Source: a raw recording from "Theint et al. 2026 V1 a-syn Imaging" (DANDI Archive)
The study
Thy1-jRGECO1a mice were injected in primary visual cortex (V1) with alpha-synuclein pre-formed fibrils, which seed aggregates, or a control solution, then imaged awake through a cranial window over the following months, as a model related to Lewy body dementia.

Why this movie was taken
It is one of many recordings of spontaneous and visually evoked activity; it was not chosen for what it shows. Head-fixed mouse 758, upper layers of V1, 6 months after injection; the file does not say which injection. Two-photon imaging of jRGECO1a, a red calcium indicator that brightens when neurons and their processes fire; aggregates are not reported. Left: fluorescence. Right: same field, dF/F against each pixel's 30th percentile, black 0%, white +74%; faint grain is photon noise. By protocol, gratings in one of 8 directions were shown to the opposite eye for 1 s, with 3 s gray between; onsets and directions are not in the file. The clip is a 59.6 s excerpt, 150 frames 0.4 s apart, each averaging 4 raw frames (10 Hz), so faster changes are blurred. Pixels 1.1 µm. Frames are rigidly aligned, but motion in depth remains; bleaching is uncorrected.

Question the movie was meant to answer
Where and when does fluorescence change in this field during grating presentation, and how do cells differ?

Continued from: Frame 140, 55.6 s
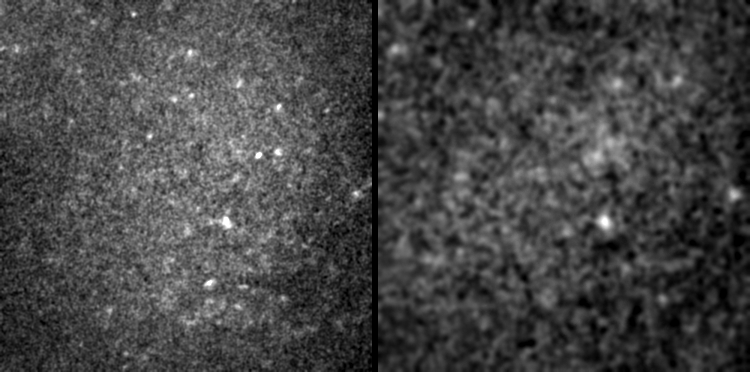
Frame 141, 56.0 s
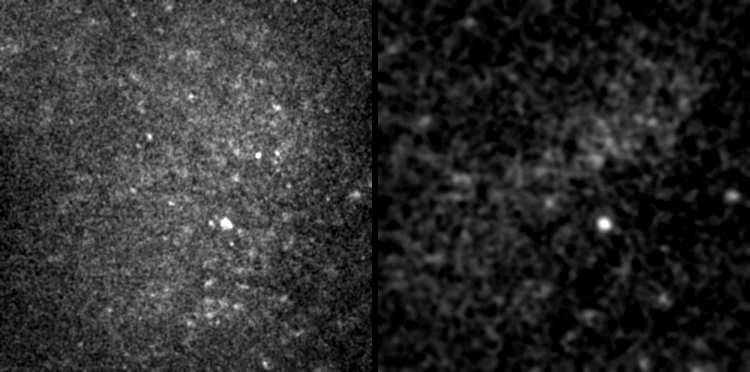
The neuron just below the field centre probably keeps spiking while the neuropil around it quiets. Its compact dF/F is at the top of the scale, as at 55.6 s, and rounder. Because it holds while the surrounding signal falls, local firing explains it better than a shared brightness change, although a better-centred cell body could add to it.

Neuropil dF/F drops from about 17% to 7% within 0.4 s, leaving a patch from the centre toward the upper right. Dendrites and axons there may still hold calcium, while input elsewhere wanes. This line's sensor loses half its signal in 110 to 180 ms in other work (PMC6181368), so clearance at the end of a shared input could account for the drop. Plane movement is probably superimposed: some upper-field spots fade, other small spots appear in the lower field, and the fixed landmarks are still slightly below their usual contrast. Weak signals newly evident toward the lower right may therefore be revealed tissue rather than new firing.

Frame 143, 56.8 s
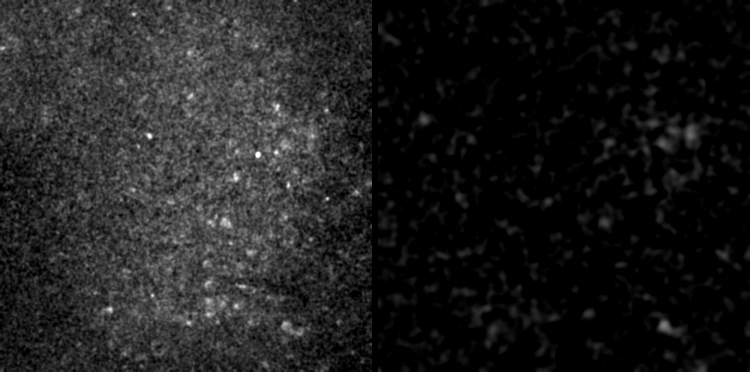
The neuron just below the field centre probably stops firing and clears its calcium as the surrounding network quiets. Its dF/F steps down from saturated at 56.0 s to strong at 56.4 s and weak, about 19%, by 56.8 s. Its dim fluorescence remains visible, so it has not simply left the plane. It ends faster than after the 34.0 s burst, when spiking seems to have tapered; the last step matches the sensor's own decay and needs no motion.

Neuropil signal shrinks to a diagonal band by 56.4 s, where a two-lobed source stands out, perhaps a cell with an attached process. This source, another left of the central neuron and one low in the field are all near baseline or only faintly raised by 56.8 s. Brief bursts ending and calcium being cleared can explain this. With small right-flank spots sharpening and the landmarks still recovering, some plane movement may contribute. A lower-right source, weak and diffuse at 56.4 s, becomes compact and moderately raised, and two weak right-flank patches appear. New firing or revealed tissue could explain these.

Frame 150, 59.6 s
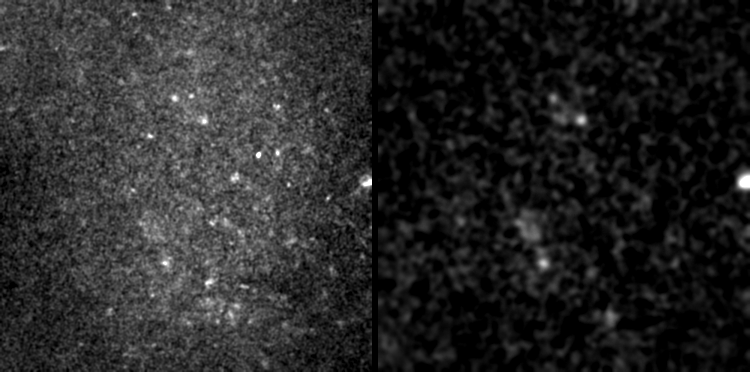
The network leaves its quiet phase through a weak neuropil rise, then a new handful of sources becomes active, most strongly at the right edge. An upper-central source builds from 57.6 s through 58.0 s to a strong peak at 58.4 s, when neuropil dF/F is modestly up across most of the field, and is near baseline at 58.8 s. The landmarks stay sharp through this, so about a second of firing that stops abruptly is likelier than a plane shift. The neuropil signal then becomes patchier, concentrating left of centre and centrally by 59.2 s. Its start, 3.6 s after the rise began at 54.8 s, roughly fits the grating cycle.

The right-edge source, which also burst at 6.4, 18.4, 32.4 and 42.0 s, is moderately raised at 57.6 s, near baseline at 58.8 s, weakly raised at 59.2 s and saturated by 59.6 s while neuropil falls. A spike burst is likely, though the source is cut by the border and sideways movement could add signal. Two compact upper-central sources and a patch with a spot below it, left of centre, also appear. One of the pair is the source seen at 25.2 and 42.0 s; this time the landmarks are near their usual contrast, which makes firing more credible, though they dipped at 59.2 s.

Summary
In upper-layer V1 neurons, spikes admit calcium, jRGECO1a brightens, and it dims as calcium is cleared. Cell activity here was sparse and moved between neurons. The neuron just below the field centre burst at 0.4 to 1.6 s, fired from 5.6 to 7.6 s, probably through sustained spiking, and burst again at 12.0, 16.8, 34.0 and 55.6 s. The lower-left source was strong at 0.0, 8.0 to 10.8, 12.0, 28.0 and 33.6 s, several times with the source just below and to the right of the low neuron. The low neuron was strong at 2.8 to 5.2 and 36.4 s, lower-right neurons at 12.0, 32.0 and 40.0 s, and a right-edge source at 6.4, 18.4, 32.4, 42.0 and 59.6 s. Half of the sensor's signal is lost in 110 to 180 ms in this kind of mouse (PMC6181368), so falls within one frame fit clearance, and slower fading, as at 34.4 to 35.6 s, suggests firing that tapers off.

Neuropil rose about every 4 s, at for example 3.2, 7.2, 15.2, 23.2, 43.2, 47.6, 51.2 and 55.6 s, and fell below baseline between. Plane shifts, seen as loss of contrast in fixed landmarks, occurred at 24.4 to 25.2, 41.2 to 44.0 and 54.8 s, with a partial recovery to 56.8 s.

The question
Largely answered for neuropil, partly for cells. Field-wide neuropil carries its strongest rhythm at 4.0 s, the grating period. It is higher at one phase of the cycle in 14 of 15 cycles, and stays so when shifted frames are left out. Two other mice shown gratings have a 4 s component too; this mouse's two black-screen recordings, at earlier months, do not, though a third black-screen recording, from another mouse, has a weak one. Gratings therefore probably drive the neuropil, which in other V1 work responds to gratings more reliably than cells (PMC5519560). Off-cycle rises (5.2, 16.8 s) point to ongoing activity as well.

Single cells changed most strongly and differed in burst length, recurrence and partners. Most showed no clear preference for the phase of the neuropil rise, and the central neuron none. Onsets and directions are missing, so tuning cannot be judged, nor can effects of the unstated injection. Signals during plane shifts are least secure.

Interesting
1. The neuron just below the centre burst repeatedly, at irregular intervals and scattered phases of the 4 s cycle. It may be driven by internal state, or be tuned to occasional gratings with varied delay. Confidence is high that these were bursts, low about cause. Align the full recording to onsets, directions, pupil and running, and compare with gray-screen periods.

2. Two low sources, the lower-left one and one toward the lower right, fired mostly just after the neuropil rise ended (8.0, 12.0, 16.0, 28.0 s; 24.0, 32.0, 40.0 s). They could respond to the end of a grating or the return of gray, or be released when input falls. The dark fields kept sharp landmarks, so tissue tilt is less likely than a pause in input. Confidence is moderate in the timing, low about cause, as many cells were compared. Test with known onsets, varied grating durations and a calcium-insensitive fluorophore.

3. The bright central spot stayed nearly flat in dF/F while nearby cells changed, apart from stretching, mainly during plane shifts. It could be sensor in lysosomes, or a silent or unhealthy cell with high resting calcium. Lysosomal spots inside active cells still followed their responses, about 20% reduced (PMC4846379), so its host cell, if any, was probably quiet. Confidence is high that it was flat, low about identity. Test with a high-resolution stack, then LAMP1 and phospho-synuclein staining of the relocated spot.

